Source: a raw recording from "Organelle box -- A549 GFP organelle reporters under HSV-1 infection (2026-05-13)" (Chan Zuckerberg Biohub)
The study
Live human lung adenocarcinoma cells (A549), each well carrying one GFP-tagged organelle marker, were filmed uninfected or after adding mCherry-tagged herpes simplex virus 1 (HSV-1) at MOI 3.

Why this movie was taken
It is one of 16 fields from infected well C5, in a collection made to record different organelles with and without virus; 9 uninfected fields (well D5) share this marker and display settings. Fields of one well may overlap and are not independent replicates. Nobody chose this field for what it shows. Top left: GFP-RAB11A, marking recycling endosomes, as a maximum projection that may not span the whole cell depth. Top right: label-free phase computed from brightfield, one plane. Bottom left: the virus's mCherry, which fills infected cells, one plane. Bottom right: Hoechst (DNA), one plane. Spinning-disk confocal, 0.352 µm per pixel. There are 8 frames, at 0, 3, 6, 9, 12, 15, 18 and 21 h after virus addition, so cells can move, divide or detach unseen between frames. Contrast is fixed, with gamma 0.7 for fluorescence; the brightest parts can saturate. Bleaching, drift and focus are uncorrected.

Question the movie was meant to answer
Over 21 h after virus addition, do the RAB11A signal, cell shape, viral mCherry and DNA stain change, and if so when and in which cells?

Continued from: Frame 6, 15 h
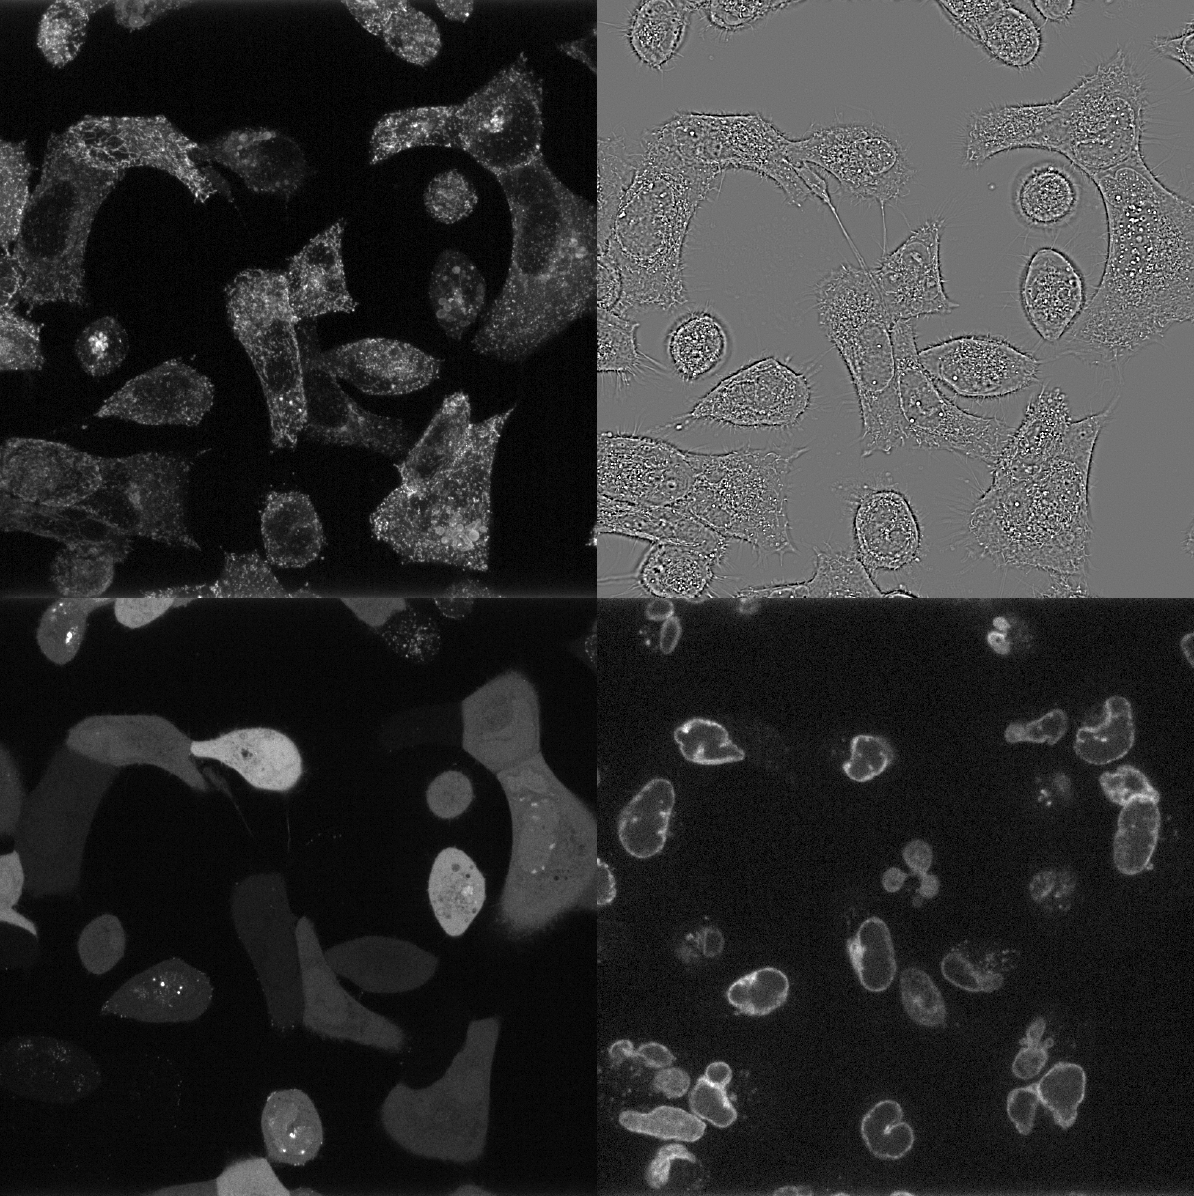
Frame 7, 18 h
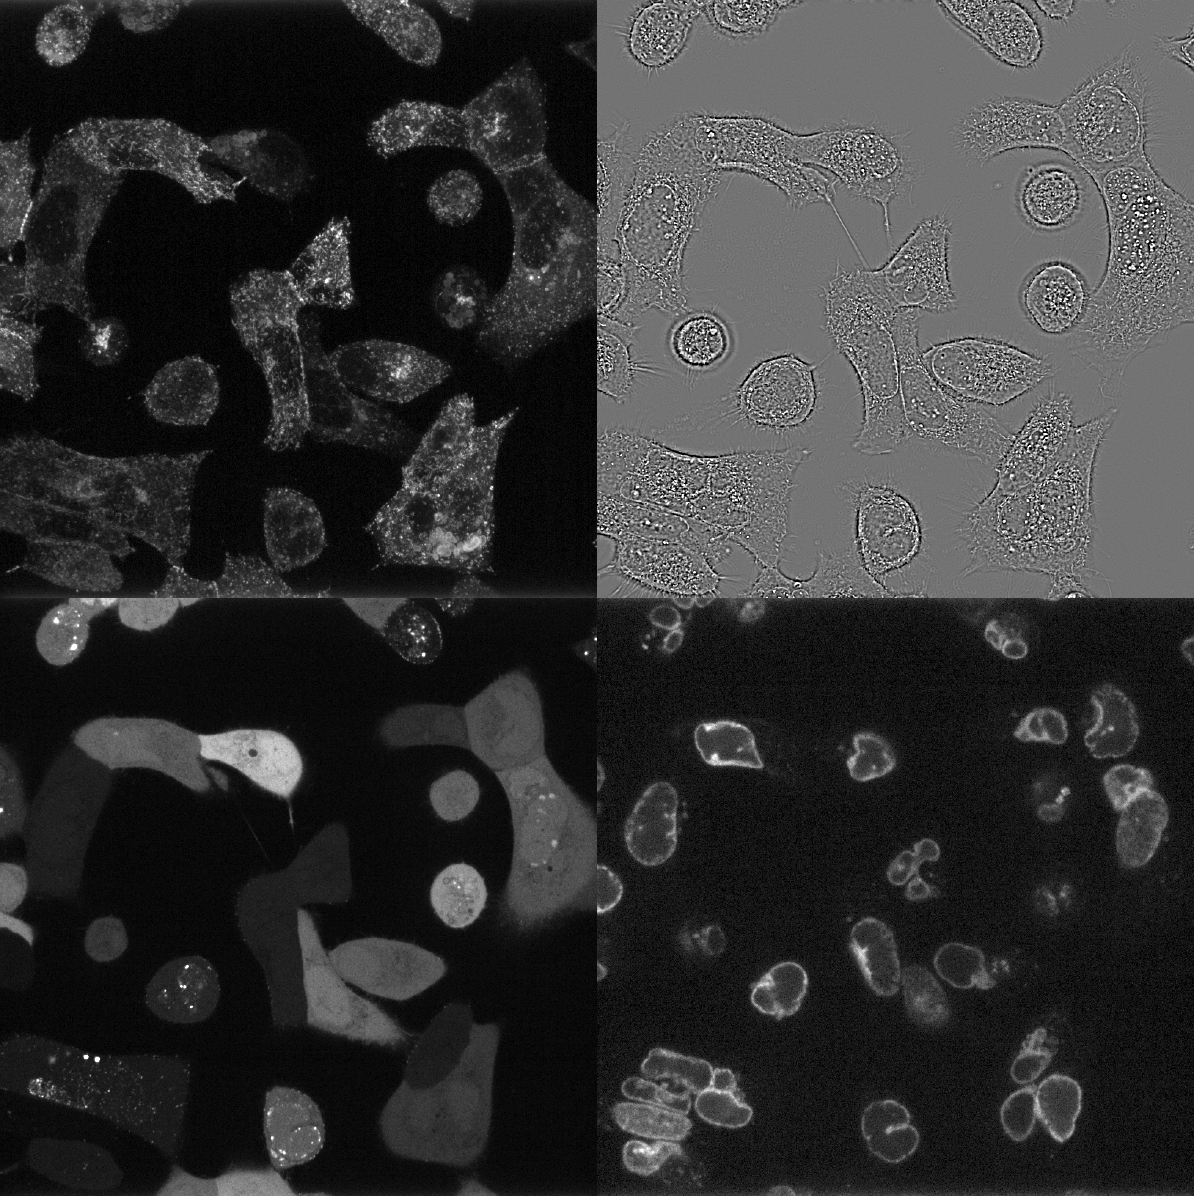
Infected cells at the lower left have probably merged into a syncytium while HSV-1 gene expression reaches the late-responding cells. At 15 h one speckled, mCherry-positive cell was divided by a RAB11A-lined border from a neighbour almost without mCherry; now the border is gone, diffuse mCherry is even across both territories, specks spread through it, and several rimmed nuclei are packed together. The adjoining strip stays mCherry-poor with a filled nucleus, so it remains separate.

The upper-central cell becomes faintly mCherry-positive as its nuclear lobes change from filled to rimmed in Hoechst, so my 15 h use of it as an uninfected example of lobing no longer holds. The lower-central spindle brightens sharply while its nucleus hollows and RAB11A gathers beside it, fitting progression of infection, though focus may contribute.

RAB11A remodelling is not uniformly progressive. The large lower-right cell keeps its swollen compartments, now slightly brighter and more tightly grouped, so the swelling is not a passing fluctuation. The upper-left cell's branching network has broken into short threads and puncta. The bright right-hand spindle has rounded up, crowding its vacuoles into a compact cluster.

The focus-bearing left-hand cell has also rounded, and its mCherry foci are more numerous again, so their earlier loss was not lasting dissolution. The lower-central rounded cell has foci tracing its nuclear lobes, possibly viral protein at the nuclear envelope.

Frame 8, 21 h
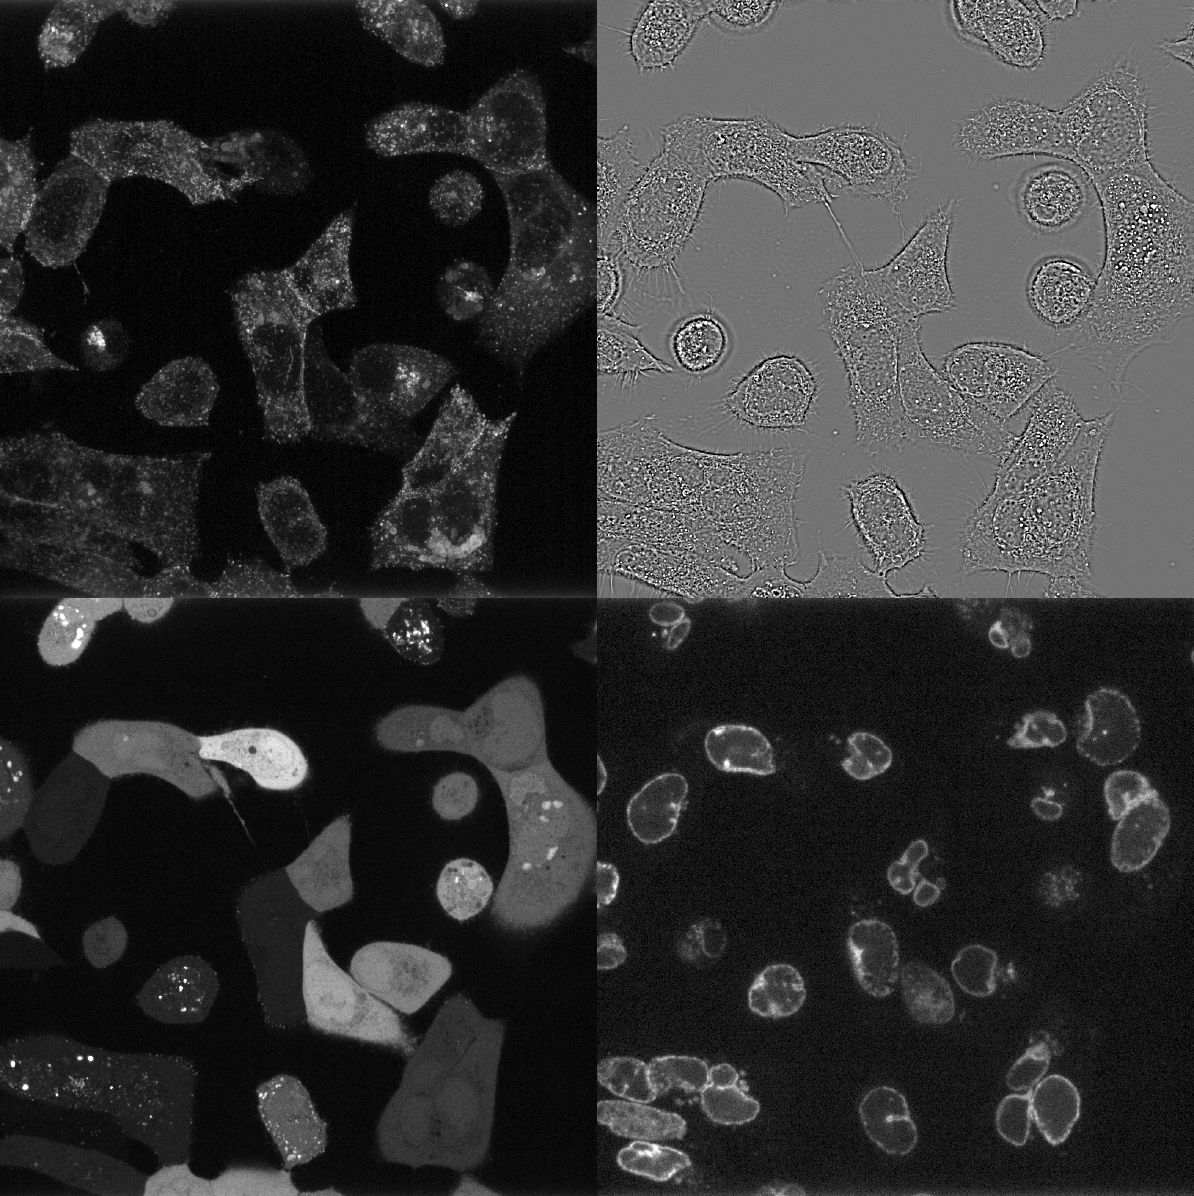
Viral expression still rises in late cells: the upper-central lobed cell has brightened about fourfold, and the lower-central spindle more modestly. The small lower-right cell beside the large two-nucleus one has more than doubled its mCherry and now nearly matches it, while the large cell has stayed about level. Fusion could do this, since HSV-1 glycoproteins can fuse cells, but so could new expression: a RAB11A- and mCherry-marked boundary persists, and two upper-central cells that matched at 18 h now differ almost fourfold. The large cell's swollen RAB11A compartments form a curved band beside its nuclei. The lower-left group keeps even diffuse mCherry around its crowded, rimmed nuclei, supporting the syncytium reading.

The spindle's RAB11A cluster coincides with a mottled, mCherry-poor zone, as if packed membranes were excluding cytosol. An upper-right cell shows a similar zone, at a junction where the sharp mCherry step of 18 h has blurred; these two cells may be joining, although their levels still differ.

The faintly positive elongated cell at the left has retracted into an oval, trailing a fibre, so shape change does not require high mCherry. Viral foci and chromatin rims persist, and even the brightest cells remain intact, so lysis is not evident by 21 h.

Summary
HSV-1 takes over the nucleus and draws on host membranes, while RAB11A normally returns endocytosed cargo to the cell surface. At 0 and 3 h, these A549 cells carried dispersed RAB11A puncta, textured chromatin and no visible viral mCherry. By 6 h, about five cells were faintly mCherry-positive and many cells, including mCherry-negative ones, had narrowed and separated. Reporter expression then rose in a staggered way: strongly in a few cells at 9 h, in most by 15 h and in late responders at 18–21 h. Differences in dose or entry time probably explain the stagger. From 6–9 h, Hoechst hollowed and formed rims in a growing number of nuclei, probably as replication compartments displaced host chromatin, as in other HSV-1-infected cells [PMC6832731]. Neighbours probably fused: at the lower right between 9 and 12 h and at the lower left between 15 and 18 h. RAB11A responses diverged: threads and a branching network appeared and broke up in one cell (12–18 h), swollen compartments appeared from 9–12 h in two of the brightest cells and by 15 h in the lower-right syncytium, and juxtanuclear clusters grew elsewhere. Some cells rounded, others respread, and no lysis was evident by 21 h.

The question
Largely yes. Viral mCherry clearly changes: absent at 0–3 h, just detectable at 6 h, then widespread but unequal through 12–21 h. Hoechst shifts from filled to rimmed nuclei, roughly 6 of 26 measured at 9 h and 17 of 24 at 21 h; in three uninfected fields few nuclei measured as rimmed, at most 7 of 53 at any time. Cell shape changes from 6 h, reversibly in some cells and without matching mCherry level. Cells covered about 70% of the field at 3 h and 47% at 9 h, whereas uninfected cells kept spreading to over 90% by 21 h and continued dividing, so retraction goes with infection, although only one uninfected well was compared. RAB11A is reorganised most visibly at 12–21 h, in a subset including the crescent-shaped cell, lower-right cell, right-hand spindle, small left-hand cell and lower-central spindle; many infected cells keep puncta. Uninfected cells kept puncta and juxtanuclear patches; only one showed a small cluster of rounded vesicles, so the large swollen clusters are probably infection-related. Overall GFP dimming was similar without virus and is not a viral effect here.

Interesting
1. Swollen RAB11A compartments, some 3–4 µm across, arise first in two of the brightest mCherry cells but later in one of moderate level. Recycling endosomes may fuse or fail to shed tubules, or the marker may join viral assembly membranes: HSV-1 envelopment uses recycling endocytic membrane [PMC8262985]. The change is clear; its cause is uncertain. Score all fields blind, then follow transferrin recycling and use correlative electron microscopy.

2. Neighbouring infected cells probably fuse. Borders vanish, mCherry becomes even and nuclei crowd together in the lower-right (9–12 h) and lower-left (15–18 h) groups; I am fairly confident, although overlap and 3 h gaps leave room for doubt. A further lower-right match in mCherry at 21 h is weaker, since a boundary persists and the brighter cell did not dim. Test with minute-scale imaging, a membrane dye, photobleaching across the boundary, or virus lacking glycoprotein B, complemented for entry.

3. Viral mCherry forms bright foci over some nuclei, even where diffuse signal is weak, and the foci fluctuate over time. They could be nuclear or envelope-associated viral assemblies, or aggregates. The foci are clear, but their location is unsure in one plane. Test with z-stacks, capsid and lamin staining, and identification of the tagged viral protein.

